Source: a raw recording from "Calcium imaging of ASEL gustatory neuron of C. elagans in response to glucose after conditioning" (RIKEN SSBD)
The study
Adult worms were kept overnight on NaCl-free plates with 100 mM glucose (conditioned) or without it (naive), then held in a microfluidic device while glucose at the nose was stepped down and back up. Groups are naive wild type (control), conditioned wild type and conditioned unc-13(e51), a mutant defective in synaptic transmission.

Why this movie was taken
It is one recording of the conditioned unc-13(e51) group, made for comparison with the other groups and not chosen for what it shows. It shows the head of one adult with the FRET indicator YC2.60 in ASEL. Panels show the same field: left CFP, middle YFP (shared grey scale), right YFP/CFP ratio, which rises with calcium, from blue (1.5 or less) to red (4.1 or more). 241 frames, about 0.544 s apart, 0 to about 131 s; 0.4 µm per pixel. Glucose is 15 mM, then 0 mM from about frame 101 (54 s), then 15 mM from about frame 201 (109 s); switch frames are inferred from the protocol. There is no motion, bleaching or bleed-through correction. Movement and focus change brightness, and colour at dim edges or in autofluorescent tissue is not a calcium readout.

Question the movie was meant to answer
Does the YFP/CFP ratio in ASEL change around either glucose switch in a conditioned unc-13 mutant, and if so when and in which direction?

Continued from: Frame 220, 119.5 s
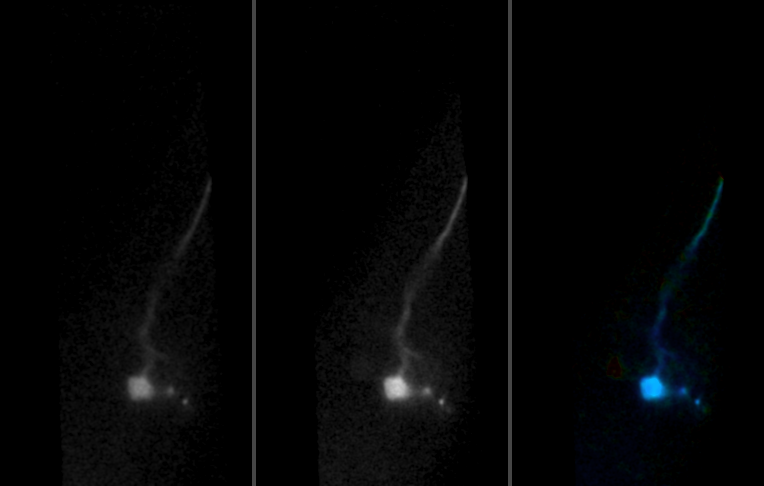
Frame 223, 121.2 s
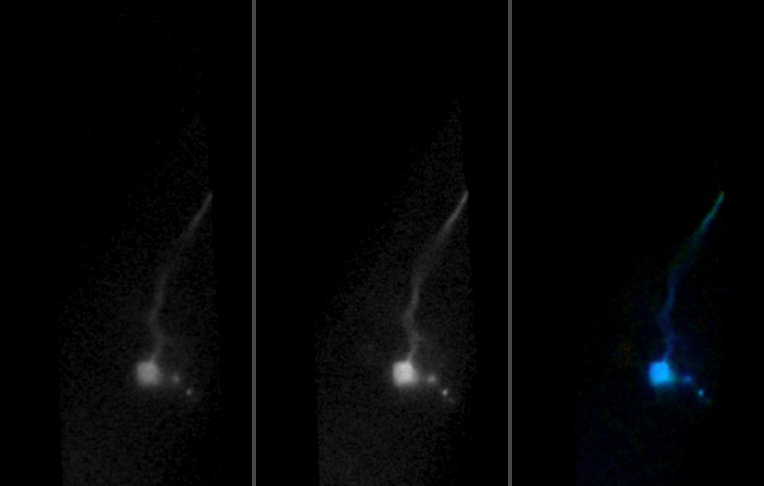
ASEL stays at low calcium about 12 s after glucose is inferred to have returned, so its suppression is holding. The soma's YFP/CFP ratio edges down slightly around 120.6 s and then stays there. The axonal spots and proximal dendrite also remain low, and nothing resembles the rebound that followed the 106.4 s dip within 3 s. The near-levelling suggests that calcium entry and clearance are approaching a new balance, probably with most voltage-gated calcium channels closed. Slow calcium release from YC2.60 could account for the last small decline, and focus or bleaching could contribute.

Meanwhile the soma advances toward the nose by roughly two-thirds of its width, and the proximal dendrite buckles again as the tissue shortens ahead of it. The ratio does not climb with this movement, which strengthens the case that the low state is physiological. The distal dendrite still reads higher but remains too dim to show regional calcium retention.

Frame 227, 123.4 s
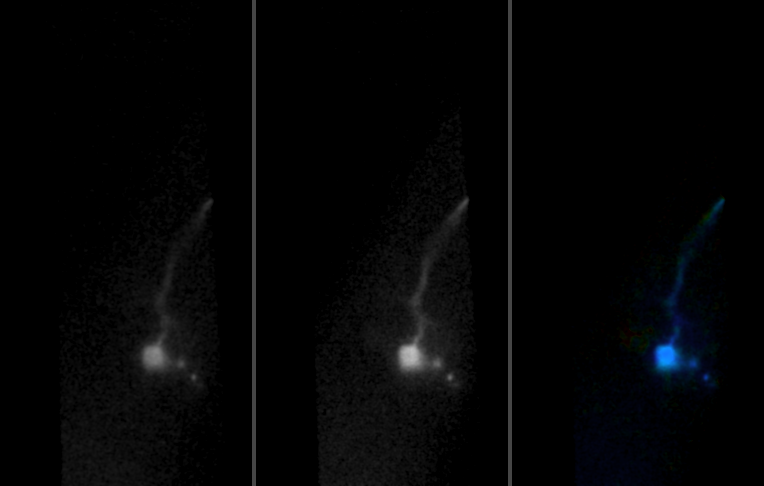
ASEL's calcium probably edges down again about 14 s after glucose is inferred to have returned, so my suggestion that it was approaching a new balance was premature. The soma's YFP/CFP ratio changes little at first, steps lower by 122.3 s and reaches its lowest level yet at 123.4 s. The nearest axonal spots also read lower, as continued repolarization and calcium clearance across the cell would produce. The slow pace now fits a tail of pumping and calcium release from YC2.60 after most entry has stopped, although YFP bleaching would add a downward drift.

The soma barely moves until after 122.3 s, then advances toward the nose by roughly two-thirds of its width, buckling the dendrite between soma and field edge. The first step down therefore precedes most of the movement, but focus may contribute to the last one. The distal dendrite loses some of its higher-ratio appearance by 123.4 s; as it bends and dims there, this cannot be read as delayed local clearance.

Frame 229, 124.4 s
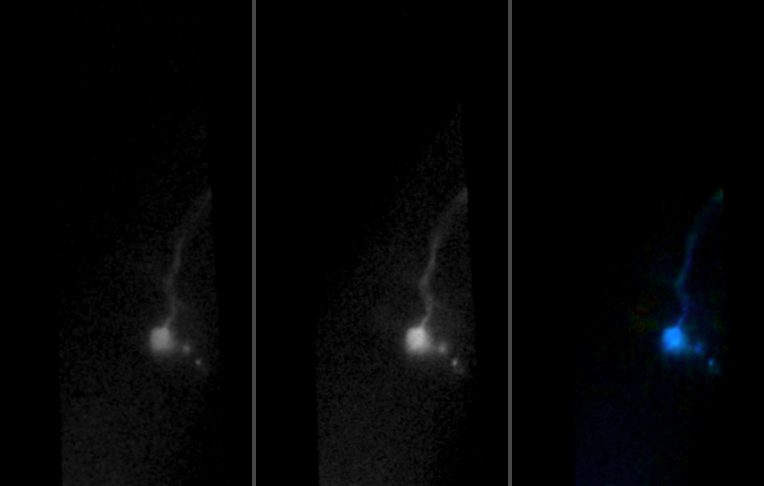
ASEL keeps its calcium low about 15 s after glucose is inferred to have returned. The soma's YFP/CFP ratio stays close to its 123.4 s value, with neither a further clear step down nor a rebound. Most voltage-gated calcium entry therefore probably remains shut off, although one second is too short to tell a new balance from the slow tail of clearance and YC2.60 calcium release.

The soma advances toward the nose by roughly another three-quarters of its width, slightly faster in the first half-second. The kinked proximal dendrite and axonal spots travel with it, so the tissue is now being carried forward more than the dendrite is buckling. Because the low ratio survives this movement, focus alone is a less likely cause of the 123.4 s low. The distal dendrite dims and blurs at the field edge, and the outer axonal spot's slightly higher ratio is also too close to that edge to report calcium.

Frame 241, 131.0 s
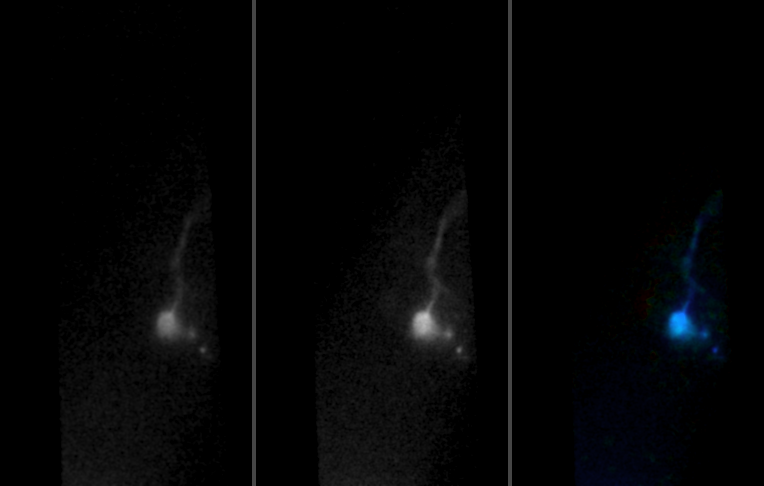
ASEL stays suppressed to the end of the recording, about 22 s after glucose is inferred to have returned. The soma's YFP/CFP ratio slips slightly to a low around 126.6 to 127.7 s, then edges up by 131.0 s, still far below the glucose-free plateau. A little calcium entry may be resuming, but the axonal spots do not clearly rise with it. The upturn also coincides with the soma moving forward by about two-thirds of its width, so focus or channel alignment may explain it. YFP bleaching alone would not reverse.

A faint oblique process now meets or crosses the dendrite ahead of the soma, supporting the looping-axon idea without showing whether it branches there.

In this conditioned unc-13 animal, ASEL's calcium rises on glucose removal and falls after its return. The lasting fall starts at the inferred switch, although the 106.4 s dip had already lowered the level it fell from. Substantial UNC-13-dependent transmission therefore seems unnecessary, favouring ASEL's own sensing; peptides, gap junctions and osmotic effects remain possible. Whether conditioning created the response requires the other groups.

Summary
ASEL samples chemicals at the nose through its sensory cilium. In other work, depolarization opens voltage-gated calcium channels along the cell (PMC6401061). Here YC2.60 reports that calcium through its YFP/CFP ratio. In 15 mM glucose (0 to about 54 s), the soma's ratio starts near mid-scale, settles within 4 s and then wanders between about 2.2 and 2.65, with lows near 13, 20, 27, 38, 47 and 54 s. At the inferred glucose removal it climbs steeply, with a time constant near 1 s, and the dendrite and putative axon rise with it. Calcium then stays generally high (ratio near 3.8) for about 50 s, with brief dips near 69, 85 and 94 s, as sustained but unsteady depolarization would produce. The plateau breaks to a low near 106.4 to 107 s, partly recovers at 109.2 s, then falls from the inferred glucose return with a time constant near 4 s. The ratio nearly levels off around 119 s, slips a little further and stays low to 131 s, probably through channel closure, calcium clearance and slow indicator unbinding. Head movement shifts the soma repeatedly but does not readily explain the large changes.

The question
Yes: the ratio changes around both switches, rising when glucose is removed and falling when it returns. It is 2.3 at 54.0 s, 3.1 by 55.1 s and 3.8 by 57.9 s, and remains high at 89.5 s. Around the return it falls from about 3.55 at 109.2 s to 2.8 at 111.9 s and 1.96 at 119.5 s, and stays below 2 to 131.0 s. The fall starts at the inferred switch, but the earlier dip, which recovered only partly, and the abrupt movement at 111.3 to 111.9 s cloud its first seconds. Substantial UNC-13-dependent transmission therefore seems unnecessary in this animal, as in other work for ASE responses to NaCl (PMC6401061), but peptides, gap junctions and osmotic or flow effects remain possible. One recording cannot show what conditioning or the mutation changes: among five others checked, one naive and one conditioned wild type and one unc-13 animal also rose at the switch, one unc-13 animal rose several seconds late, and one showed no clear time-locked rise.

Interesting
1. ASEL's plateau is sustained but unstable, with dips shared by the neurites and a deep one at 106.4 to 107 s before the switch. Intrinsic voltage swings could produce this. In the 69 and 107 s dips CFP rises as YFP falls, and nose position does not track the ratio along the plateau up to 102 s. Confidence is moderate, because focus may contribute. Longer glucose-free recordings with voltage imaging, and calcium-channel mutants, would test it.

2. ASEL ends below its starting ratio and its pre-switch lows, even when the soma is back at a matched position. Active suppression after prolonged activity could explain this. YFP bleaching is possible but less favoured, because CFP and YFP dim together along the plateau while the ratio holds. Confidence that the ratio undershoots is high, and that calcium does is moderate. Unstimulated bleaching controls, longer recovery and repeated steps would separate them.

3. ASEL's response has an OFF direction for glucose, whereas in other work it is excited by rising NaCl. Glucose might act by suppressing ongoing sensory drive. Confidence in the direction is high for this animal, but low for the mechanism. Osmotically matched steps, cGMP-channel mutants, and peptide-release or gap-junction mutants combined with unc-13 would help identify the route.

